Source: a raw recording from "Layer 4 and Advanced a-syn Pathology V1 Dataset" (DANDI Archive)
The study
Alpha-synuclein preformed fibrils, which seed Lewy-like aggregates, were injected into mouse primary visual cortex (V1), and neuronal calcium was imaged there in vivo: in layer 4 at 3-6 months after injection, and in another mouse line at an advanced stage of pathology.

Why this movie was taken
One of many runs, visual or spontaneous, collected to follow V1 activity. Live Scnn1a-Cre:GCaMP8s mouse 1269, 4 months after injection; the file does not say whether it got fibrils or was a control. The run is labelled DG, read as drifting gratings; stimulus times are not stored. Two-photon imaging of GCaMP8s, mainly in layer 4 excitatory neurons; it brightens when they fire and does not label aggregates. Left: fluorescence. Right: rise above each pixel's 30th percentile in this clip, 0% (black) to +101% (white); fine speckle is noise, embossed edges are tissue motion. The clip is 59.6 s of a longer run: 150 frames, each averaging 4 raw frames taken at 10 per second, so brief events are blurred. Frames were rigidly aligned and smoothed; bleaching was not corrected. Scale not recorded; the picture may be rotated or mirrored.

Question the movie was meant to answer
Which cells, if any, change in calcium signal during the visual stimulation run, when, and are changes shared or separate?

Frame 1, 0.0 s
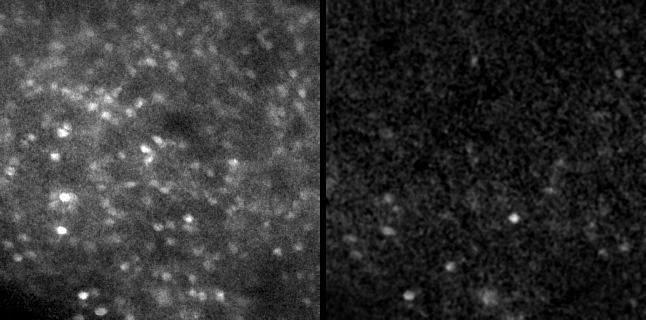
Layer 4 excitatory neurons fill this patch of mouse V1, packed as small somata among GCaMP8s-bearing neurites. They receive visual input from the thalamus and amplify it through local recurrent synapses, while inhibitory cells, not targeted by this Cre line, restrain them. When a neuron spikes, calcium enters through voltage-gated channels and binds GCaMP8s, so brightness follows firing, smoothed here by 0.4 s averaging. In mouse V1 generally, each grating drives mainly the neurons tuned to its orientation and direction, so different subsets should take turns. The run asks whether cells respond separately or together; alpha-synuclein seeding could disturb that, but this animal's treatment is unknown and aggregates are unlabelled.

At the start, activity is sparse. About a dozen scattered somata sit above their own baselines, most strongly one isolated neuron below the centre of the field, while most of the population and the neuropil stay near baseline. Bright resting fluorescence is a poor guide: several of the brightest cells are barely raised, probably because they hold more indicator or resting calcium. A broader, softer glow near the lower edge may be an out-of-focus cell or local neuropil. The dark gap near the centre is probably a vessel or its shadow. Without stimulus times, these elevations could be visual or spontaneous.

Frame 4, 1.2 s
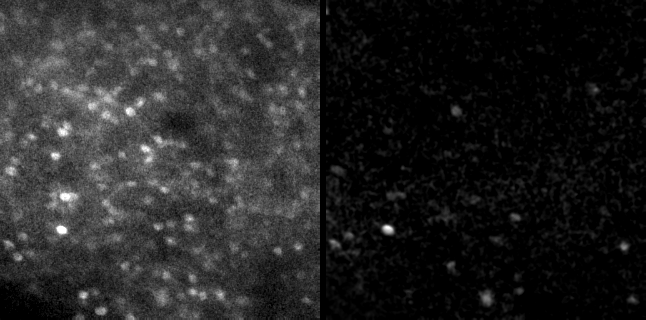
Individual neurons are trading places rather than firing together. One brightly labelled soma on the left, moderately raised at the start, doubles its rise within a single 0.4 s bin and stays high through 1.2 s. Its calcium has not begun a clear fall, so it probably keeps spiking rather than firing one brief burst. Meanwhile the isolated neuron below the centre holds through 0.4 s and then falls, and one soma near the lower edge fades over about a second, as expected when firing stops or tapers and calcium is pumped out and buffered. Another neuron, to the left of the presumed vessel gap, rises by 0.4-0.8 s, while the soft lower-edge glow persists.

The neighbours of the strongly active cell stay near baseline, so its drive looks cell-specific, perhaps tuned input, though spontaneous firing would look the same. The diffuse background also dims by about a tenth across the field. Falling shared neuropil activity, early bleaching or a whole-field brightness change could explain it; a focus shift is less likely, because the same resting cells stay equally sharp.

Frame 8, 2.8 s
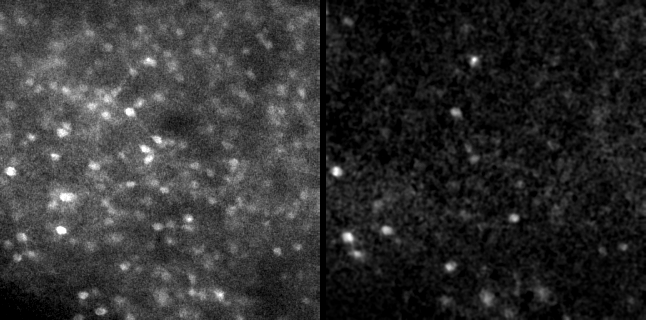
A second set of layer 4 neurons joins in one by one, with staggered onsets rather than a shared burst. A soma at the left edge jumps by 1.6 s and is still high at 2.8 s. A cell in the lower-left group fires abruptly by 2.0 s and then fades, while its close neighbour climbs steeply, reaching its highest level so far at 2.8 s. This opposite timing in adjacent cells argues against a common local drive or a focus shift. A soma farther along the lower field and another in the upper field also climb, and the isolated neuron below the centre recovers, so it was only pausing.

The left soma that was strongest at 1.2 s declines gradually. GCaMP8s generally decays faster than this after a brief burst, so its firing is probably tapering rather than stopping. Several new responders lie close together, but the scatter of the others fits the largely intermixed, only weakly clustered tuning known in mouse V1 (PMC4974656); spontaneous firing remains possible.

The diffuse background dips and recovers, so bleaching alone cannot explain its earlier dimming.

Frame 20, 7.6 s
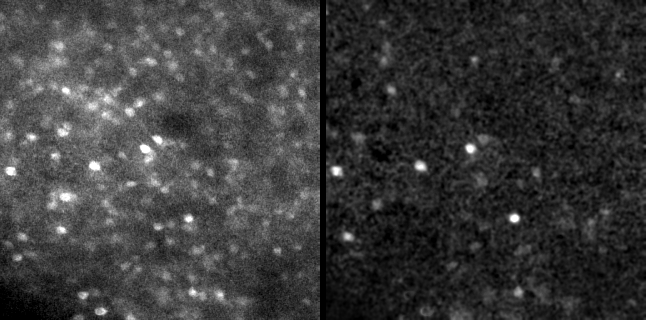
Layer 4 activity turns over partly as a set. By 4.4 s, the upper-field soma, the lower-field soma and the isolated neuron below the centre have all dropped from their 3.6 s levels, just as a neuron beside the presumed vessel gap switches on and stays high through 7.6 s. Distant cells falling together while another starts would fit a change of grating, but spontaneous turnover or chance overlap could look the same.

Other neurons keep their own time. The rising lower-left cell reaches the top of the display range by 3.2 s, stays there to about 5.6 s and then declines slowly, too slowly for a single brief burst, so its firing probably tapers. The left-edge soma dips at 4.0 s and again around 5.2 s and recovers each time, suggesting renewed spiking.

The isolated neuron fires again by 6.8 s and strengthens at 7.6 s, when a cell left of centre, moderately raised around 3.6-4.8 s, also jumps. That return suggests recurring input, though no stimulus record confirms it. Most of the population stays near baseline, so there is no network-wide burst.

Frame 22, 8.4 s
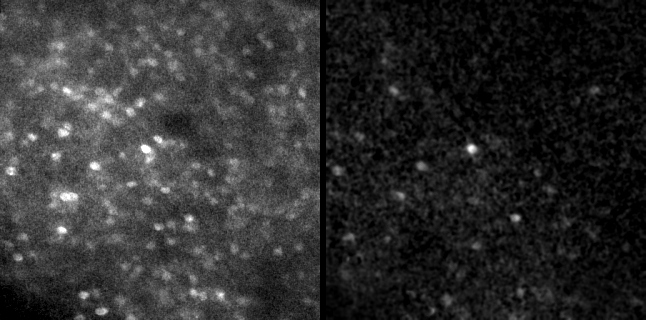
Several layer 4 neurons quiet together while one keeps going. The left-edge soma, the cell left of centre and the isolated neuron below the centre are still clearly raised at 8.0 s, then lose about two fifths of that by 8.4 s. The lower-field soma fades a step earlier. Falls this quick fit firing that stops or drops sharply while calcium is cleared, and their overlap would suit the end of a shared input such as a grating, though spontaneous activity could also wane together.

The neuron beside the presumed vessel gap stays strongly raised, so its drive outlasts theirs, and a soma in the lower-left group rises weakly at 8.4 s.

The diffuse signal also dims across the field from 8.0 s, by less than a tenth, as if neuropil activity were falling. The three somata fall several times further and the resting cells keep their appearance, so neither the field-wide dimming nor a focus shift explains the shared decline.

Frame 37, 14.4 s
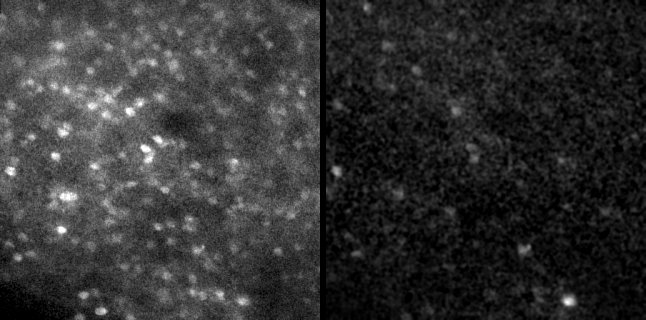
Layer 4 passes through a lull and then rebuilds with mostly different neurons. The neuron beside the presumed vessel gap, the last strong holdout, fades through 9.6 and 10.4 s and is near baseline by 11.2 s, so its firing probably stopped or tapered while calcium was cleared. The diffuse signal bottoms out during this fade and recovers by 11.2-12.4 s; the resting cells stay equally sharp, so this looks more like fluctuating neuropil activity or a whole-field brightness change than focus or bleaching.

Two adjacent somata at the lower edge then overlap without matching: one is active by 10.4 s, both are strong at 11.2 s, and only the first remains raised at 12.4 s. Shared input plus different tuning or thresholds could explain this. The earlier left-edge soma returns by 12.4 s and persists, showing recurrent activity.

By 13.6 s two neighbours of the gap neuron rise modestly, and by 14.4 s a previously quiet cell along the lower edge fires strongly. A lull followed by new responders would suit a gap between gratings, but spontaneous turnover remains equally possible.

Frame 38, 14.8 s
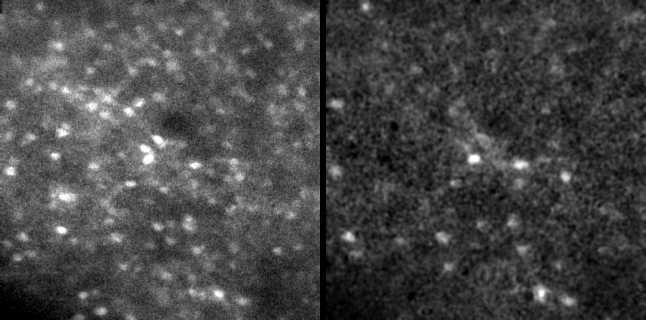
Layer 4 shows its first abrupt shared recruitment of the clip, within one 0.4 s bin. About nine scattered somata start together, more than independently timed cells would produce by chance. The strongest are one of the two neurons next to the gap neuron, modestly active at 14.4 s, and two cells farther along the same level; others join on the left and in the lower field. The diffuse signal climbs too, by about a tenth everywhere, as expected if many axons and dendrites become active at once. Most neurons still stay near baseline, so this is a selective ensemble, not a whole-network burst.

Onset of a grating, with thalamic drive amplified by recurrent synapses, would fit; so would a spontaneous or arousal-linked event, since ensembles of coactive neurons occur both spontaneously and under visual stimulation in mouse visual cortex (PMC8376248). A small tissue slip may contribute to the weaker rises, but it poorly explains the strongest.

The lower-edge cell that fired at 14.4 s is already fading as its neighbour surges, so adjacent neurons still keep separate timing.

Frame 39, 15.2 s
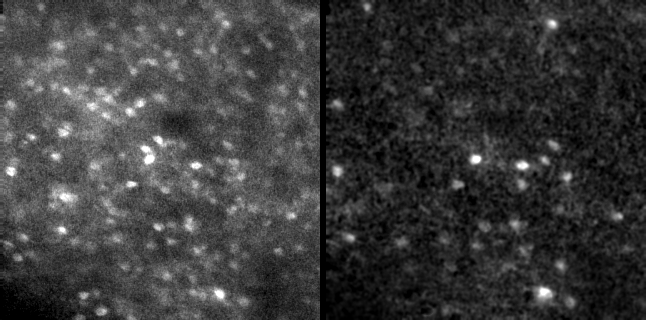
The ensemble that appeared at 14.8 s splits into a persistent core, brief participants and late joiners. The strongest neuron below the vessel gap stays bright and its partner farther along the same level is still climbing, so they probably keep spiking, and the lower-edge soma that surged also strengthens. Two lower-field somata have already lost part of their rise, and the lower-left one weakens.

New cells meanwhile join: an upper-field soma, only partly raised at 14.8 s, nearly doubles, two somata close to the persistent pair strengthen, and another rises toward the right edge. The left-edge soma and a cell left of the core also strengthen. About eight cells take a further step up in this bin, so recruitment spreads over two bins, as recurrent spread or different response latencies to a grating would produce, but spontaneous firing fits too.

The diffuse signal gives back about two thirds of its rise within 0.4 s, including the glow around the core neuron, as a brief neuropil volley could do. Tissue also slips sideways slightly, so the weakest members that appeared only at 14.8 s are uncertain.

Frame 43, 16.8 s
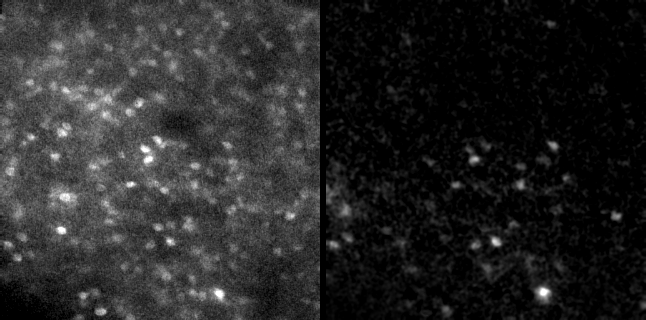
The layer 4 ensemble winds down at different rates in different cells, so its members share an onset more than a duration. The strong neuron below the vessel gap holds through 16.0 s and then weakens, while its partner loses about a third of its signal by 15.6 s and half by 16.0 s, so its firing tapers sooner. The upper-field soma fades over about a second, as expected when firing stops or tapers and calcium is cleared. The lower-edge soma stays strongly raised throughout, and one neuron near the former partner also persists, so their drive probably continues. Differences in tuning or adaptation could produce this spread, under a grating or spontaneously.

One lower-field soma runs the opposite way, climbing from 16.0 s to its highest level at 16.8 s.

The diffuse signal drops at 16.8 s by nearly a tenth, evenly across the field. Neuropil may be quieting, or overall brightness may have changed; resting cells keep their appearance, so a focus shift is a poor explanation. The left-edge soma declines from 15.6 s, before this drop, so its firing was already tapering.

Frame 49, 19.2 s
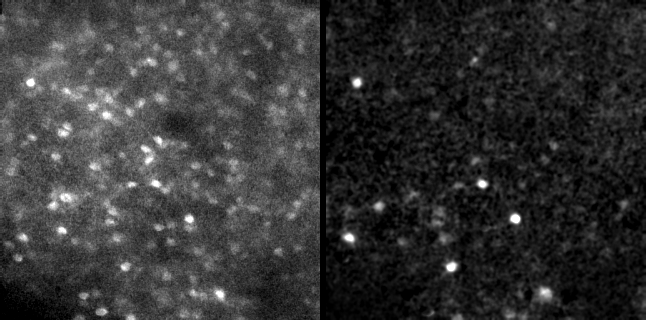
Layer 4 passes through a short trough, then hands activity to a largely different ensemble. By 17.6 s the earlier set has mostly faded, including the lower-field soma that was climbing at 16.8 s; the lower-edge soma weakens but stays raised, so its firing has probably tapered. The diffuse signal is about a fifth lower than at 16.4 s, which deepens the trough.

At 18.0 s three well-separated neurons rise together: the lower-left cell, one below the vessel gap and the isolated cell below the centre. They strengthen by 18.4 s and stay high through 19.2 s, so they probably keep spiking. An upper-left soma follows at 18.4-18.8 s, and a lower-field soma builds more slowly to 19.2 s, as different latencies or recurrent recruitment could produce. Rises this strong and compact exceed what a focus shift would explain.

The lower-left, isolated and lower-field cells were also raised together around 2.4-4.0 s, so this looks like the return of a partly fixed group, as shared tuning or mutual connections would produce.

The diffuse signal recovers alongside them, perhaps from neuropil activity. Shared onsets near 14.8 and 18.0 s hint at a stimulus cadence, but two events cannot establish one.

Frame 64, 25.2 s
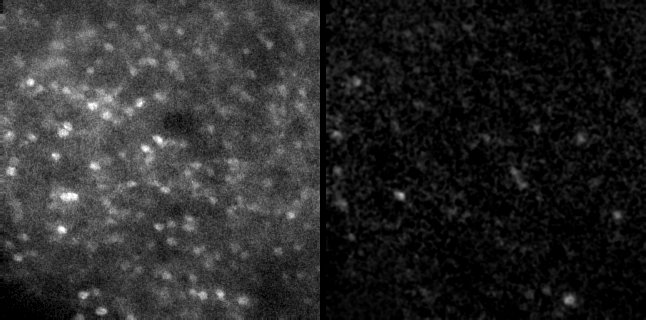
The layer 4 ensemble that formed around 18.0 s thins out, and smaller, staggered activity overlaps it before the patch nears baseline. The neurons below the vessel gap and below the centre still stand out at 20.0 s but have lost about half their rise by 21.2 s; the second lingers at that level to about 23 s, so its firing tapers rather than stops. The upper-left soma and a lower-edge soma also fade over several seconds, too slowly for calcium clearance alone.

By 21.2 s, a soma to the left of the vessel gap switches on and soon weakens, while a lower-left cell is strong again. That cell then declines as its close neighbour rises by 23.2 s and outlasts it; a similar handover occurs between two lower-edge neighbours, pointing to cell-specific drive.

At 22.4 s a weaker shared step occurs: another lower-left cell, two cells toward the lower right and one near the right edge rise together, and the left-edge soma climbs alongside them. These cells were also raised around 15 s, so part of that ensemble is probably being driven again, though so few onsets could coincide by chance. The diffuse signal dims by 25.2 s, perhaps from quieter neuropil.

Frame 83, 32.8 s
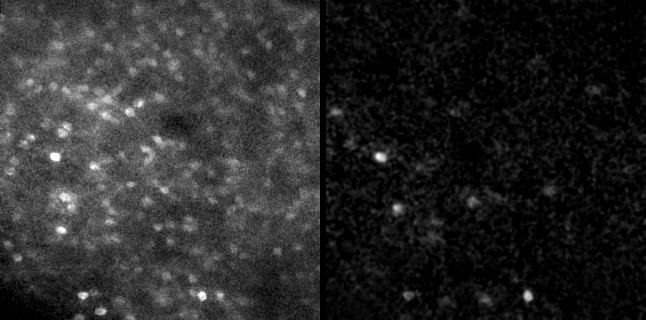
Layer 4 stays in its sparse state: single neurons fire in separate bouts and no shared ensemble forms. The lower-left and lower-edge cells active at 25.2 s fade by about 27 s, and a lower-field soma seen at 26.4 s has also nearly gone, leaving the patch almost at baseline.

A lower-edge neuron is then strongly active by 28.8 s, still raised at 30.4 s, near baseline at 31.6 s and strong again at 32.8 s, so it probably fires two bouts. A left-hand soma builds from about 29 s, is clearly raised by 30.4 s, falls back at 31.2 s and is strong from 32.0 s, while the other cell is still near baseline, so the two are driven separately. Another soma near the lower-left border appears only at 31.6 s. By 32.4 s a lower-left cell next to the one active at 25.2 s has switched on, again showing separate timing in neighbours.

The diffuse signal dips deeply around 27.2 and 31.2 s and recovers each time. Resting cells stay equally sharp through both dips, so quieter neuropil or a whole-field brightness change fits better than focus; the left-hand soma's dip at 31.2 s coincides with the second and is only partly its own. Gratings could recruit such cells singly; so could spontaneous firing.

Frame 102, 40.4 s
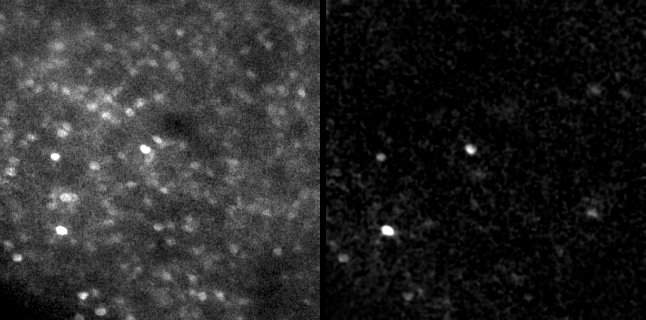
Layer 4 keeps running on a few neurons at a time, with one long bout spanning several shorter ones. The left-hand soma that was active at 32.8 s stays strongly raised to 39.6 s, dips only around 37.2 s, in step with a field-wide dimming, and drops by 40.4 s without reaching baseline. GCaMP8s signals clear much faster than that (half-decay about 0.2 s in fly neurons, PMC10060165), so it probably kept spiking. The lower-left cell is quiet by 34.0 s and the lower-edge cell falls sharply by 35.2 s; another lower-edge soma then jumps at 35.6 s and stays moderately raised.

Two somata left of the vessel gap rise at about 34.0 s, peak near 35.6 s and fade by 36.8 s, so they may share input here, unlike the earlier mismatched pairs. A cell close to the persistent soma then fires strongly at 36.4-36.8 s and has mostly decayed by 38.0 s.

By 40.4 s, two distant neurons, one beside the gap and one lower-left, are strongly active from near baseline as the persistent soma declines. This turnover would fit a grating change or spontaneous firing. The diffuse signal dips around 37.2 and 38.8 s without silencing active somata and without blurring resting cells, so it cannot explain the main responses.

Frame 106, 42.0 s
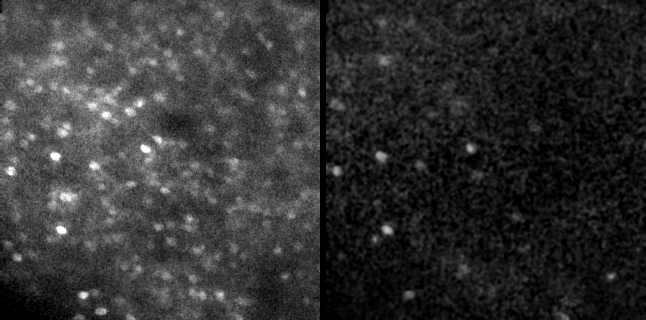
Layer 4 activity passes gradually from two strong neurons to a wider set of weaker ones. The cell beside the vessel gap and the lower-left cell hold through 41.2 s, then decline and are still raised at 42.0 s. Their parallel fade would fit a shared input waning or adapting, with firing that tapers as calcium is cleared, though two cells could also overlap by chance.

Others join before those two have quieted: the left-edge soma and a cell left of centre switch on by 41.2-41.6 s, and a lower-edge cell peaks sharply at 41.6 s and has partly faded by 42.0 s, suggesting a short burst. The gap, left-edge and left-of-centre cells were also raised together around 3.2-8.8 s, so the same combination returns. The left-hand soma, dimmest at 40.8-41.6 s but never at baseline, strengthens again at 42.0 s, so its long bout had weakened rather than ended.

The diffuse signal rises at 42.0 s, slightly more in the upper left, perhaps from neuropil activity; the faint new somata there are uncertain.

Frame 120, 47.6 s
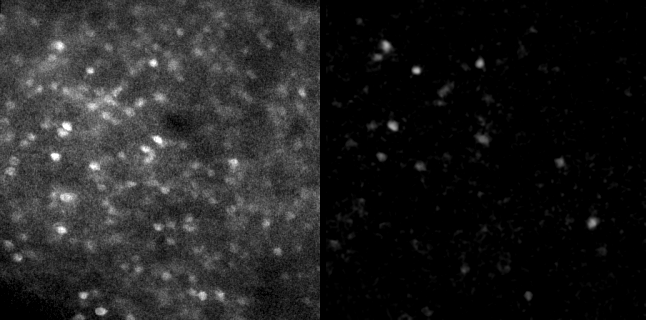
Layer 4 rebuilds a broad ensemble over about three seconds, with one marked step. The earlier pair beside the gap and at lower left fades by 44.0-44.8 s, as expected when firing stops or tapers. A soma near the left border peaks at 44.0 s, the left-edge soma below it fires from 44.4 s, and a lower-edge neuron is strong by 44.8 s. At 45.2 s about seven cells step up together, rather more than chance would give, led by two upper-left somata. By 46.8 s an upper-field soma, a left-hand cell and a lower-right cell are also strong. Staggered response latencies or recurrent recruitment could produce this order, under a grating or spontaneously.

Near the gap, the neuron active from 45.2 s is a close neighbour of the one that fired at 40.4 s, again showing separate timing in adjacent cells. The lower-edge cell has mostly faded by 47.6 s while most later recruits keep about half their rise, so the shared activity outlasts its early member.

Tissue shifts at 44.8 s make the left-hand soma's brief dimming there unreliable. The diffuse signal drops sharply at 47.6 s without resting cells blurring, as if neuropil quietened or overall brightness fell, yet compact somata remain, supporting genuine firing.

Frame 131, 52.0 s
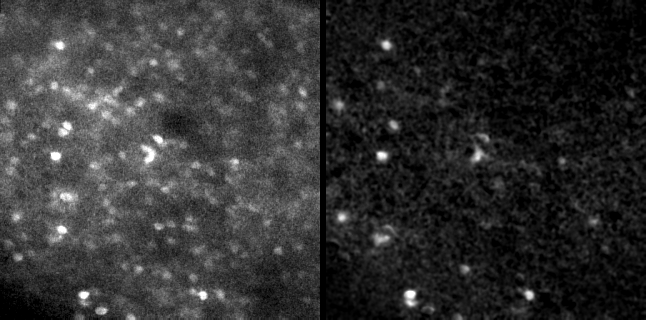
Layer 4 replaces the broad ensemble with a smaller set, and the change is staged over several seconds. The upper-field and lower-right recruits are weak by 48.4 s and nearly gone by 49.2 s, as expected when firing stops and calcium is cleared, while one upper-left soma stays raised throughout. Neighbours again take turns: beside the vessel gap, activity passes to an adjacent cell by 48.4 s, and at the lower-left border one soma fades as the cell next to it rises by 49.2-49.6 s.

Two well-separated lower-edge neurons then surge together by 50.0 s and remain strong at 52.0 s, probably through continued spiking. The left-hand soma strengthens alongside them, the upper-left soma and the left-hand cell of the earlier ensemble rise again, and a lower-left cell becomes strong by 50.8 s. Shared drive with different latencies, from a grating or spontaneous activity, could produce this; the returning cells suggest that some partners recur.

The diffuse signal bottoms near 49.2-49.6 s, about a fifth below its typical level, and recovers, so weak responses there could be hidden. At 52.0 s tissue shift distorts the outlines beside the gap, but the neuron there that led at 14.8 s is genuinely brightening; the faint new somata remain unreliable.

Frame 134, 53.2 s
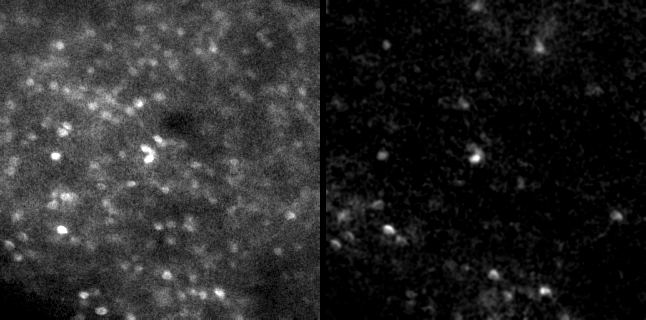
Layer 4 hands activity to another set within about a second. The two lower-edge neurons that surged together fall apart in time: one has dropped by 52.4 s, the other by 52.8 s, so their shared onset did not bring a shared end. The left-hand and upper-left somata weaken too, as expected when firing stops or tapers and calcium is cleared.

As these fade, the neuron beside the gap that led at 14.8 s becomes strong by 52.4 s and holds through 53.2 s, and the lower-left cell that fired at 40.4 s rises to a peak at 52.8 s. The immediate neighbour of one lower-edge cell is strong by 53.2 s alongside a lower-field soma, and an upper-field soma and one near the right edge switch on then too. Scattered recruits replacing an earlier set would fit a grating change, but spontaneous turnover fits equally well. The haze around the upper-field cell may be local neuropil or out-of-focus processes.

Tissue is still shifting slightly, so the crescents at the left border are unreliable, but the gap-side and lower-left signals are too large and compact to be motion alone. The diffuse signal falls by 53.2 s while compact somata rise, so a field-wide brightening cannot explain them.

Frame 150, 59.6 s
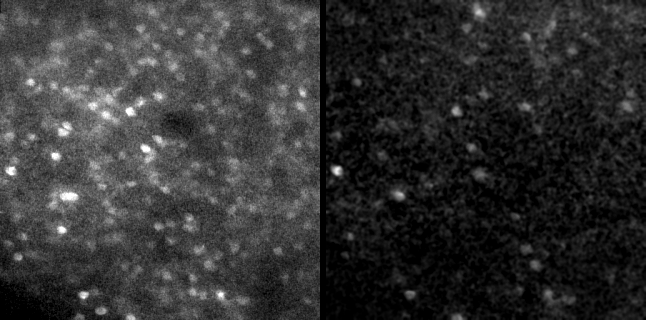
Layer 4 falls into another lull and then begins to rebuild with a different set. The upper-field and lower-field recruits are nearly gone by 54.4 s, and the gap-side neuron loses most of its rise by 55.2 s, as expected when firing stops and calcium is cleared. The lower-left cell stays moderately raised until about 57.6 s before weakening, so its drive outlives theirs. The neighbouring cell that was active around 23-25 s switches on by 55.2 s, is quiet by 57.2 s and is strong again from 58.4 s, which suggests two bouts.

From 58.4 s the left-edge soma climbs, becoming the strongest at 59.6 s. Left of the gap, the cell raised at 54.4 s has given way to its immediate neighbour. The diffuse signal is a fifth below its typical level at 54.4 s and recovers by 59.6 s with the resting cells unblurred, so neuropil activity or overall brightness is changing rather than focus or bleaching; the many faint late rises ride on that recovery and are uncertain.

Across the clip, layer 4 neurons fire mostly in separate bouts, with occasional partial ensembles. Without stimulus times or treatment, neither gratings nor alpha-synuclein can be credited.

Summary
Layer 4 excitatory neurons turn thalamic and recurrent input into spikes, and GCaMP8s reports the resulting calcium. Here the population stays sparse: of about 86 responding cells, six on average are active at once and at most 16, in bouts from under a second to about twelve seconds. Activity begins with scattered cells (0.0 s), turns over in small sets, and narrows to one strong neuron beside the vessel gap (8.4 s) before a lull near 10 s. Partial ensembles then form abruptly at 14.8-15.2 s, again at 18.0-19.2 s, weakly at 22.4 s, and at 45-47 s with a step at 45.2 s. Their members share onsets better than durations, as differing tuning, adaptation or local inhibition might produce. From about 25 to 43 s, cells fire mostly one by one, apart from a left-hand soma raised, with dips, from about 30 to 53 s. Smaller sets exchange at 50-53 s, then a lull gives way to new activity by 59.6 s. The diffuse signal swings by up to a fifth, almost evenly across the field, while resting cells stay sharp. That fits field-wide neuropil activity, which is highly coherent across mouse V1 (PMC5519560), or a change in overall brightness, better than focus.

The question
The movie answers this partly. Dozens of layer 4 cells change, mostly separately. Clear examples are the gap neuron (strong at 8.4 s, active again at 40.4-42.0 s), the isolated cell below the centre (0.0, 3.2, 7.6 and 19.2 s), and the left-edge soma (2.8, 7.6, 22.8 and 59.6 s). Shared changes are real but selective: nine somata start in the 0.4 s bin at 14.8 s and eight step up in the next, more than independently timed cells would give; motion could have added only to the weakest. No whole-network burst appears. Shared onsets do not prove a visual response: another mouse's spontaneous run shows them too, beyond chance. Without stimulus times, responses cannot be assigned to gratings; without treatment, nothing can be assigned to alpha-synuclein, although fibril seeding raised spontaneous activity and synchrony in mouse somatosensory cortex (PMC8643497). Faint late rises at 59.6 s are uncertain.

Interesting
1. Certain cells recur together. The isolated cell, a lower-field soma and a lower-left soma are raised together at 2.4-4.0 and 18.4-20.8 s, and their pairwise correlations (0.7-0.8) exceed every time-shifted comparison. Two upper-left somata and a left-hand cell at 45-48 s return in part at 50-52 s. The gap, left-edge and left-of-centre cells share 3.2-8.8 and 41.2-43.2 s, with weaker correlation. They may share tuning or recurrent connections. Confidence is moderate for the first group and low for the last; test over repeated timed gratings and darkness.

2. Adjacent cells often keep separate timing, as in the lower-left, lower-edge and gap-side groups. Overall, close neighbours are no more correlated than distant cells, and most such pairs are uncorrelated rather than opposed, so different tuning explains this more simply than mutual suppression through interneurons. I am confident of the separate timing, not its cause; map tuning, then silence interneurons.

3. One left-hand soma stays raised for most of 30-53 s, strongest at 32-40 and 50-52 s, outlasting other cells' bouts. It might be sustained drive, high excitability or early dysfunction, but single cells with bouts of 12-24 s also appear in four other recordings, two from this mouse and two from others, so the length alone is not a sign of disease. I am fairly confident of the long bout, though the display clips its brightest frames. Test with targeted electrical recording, then aggregate staining of the same cell.

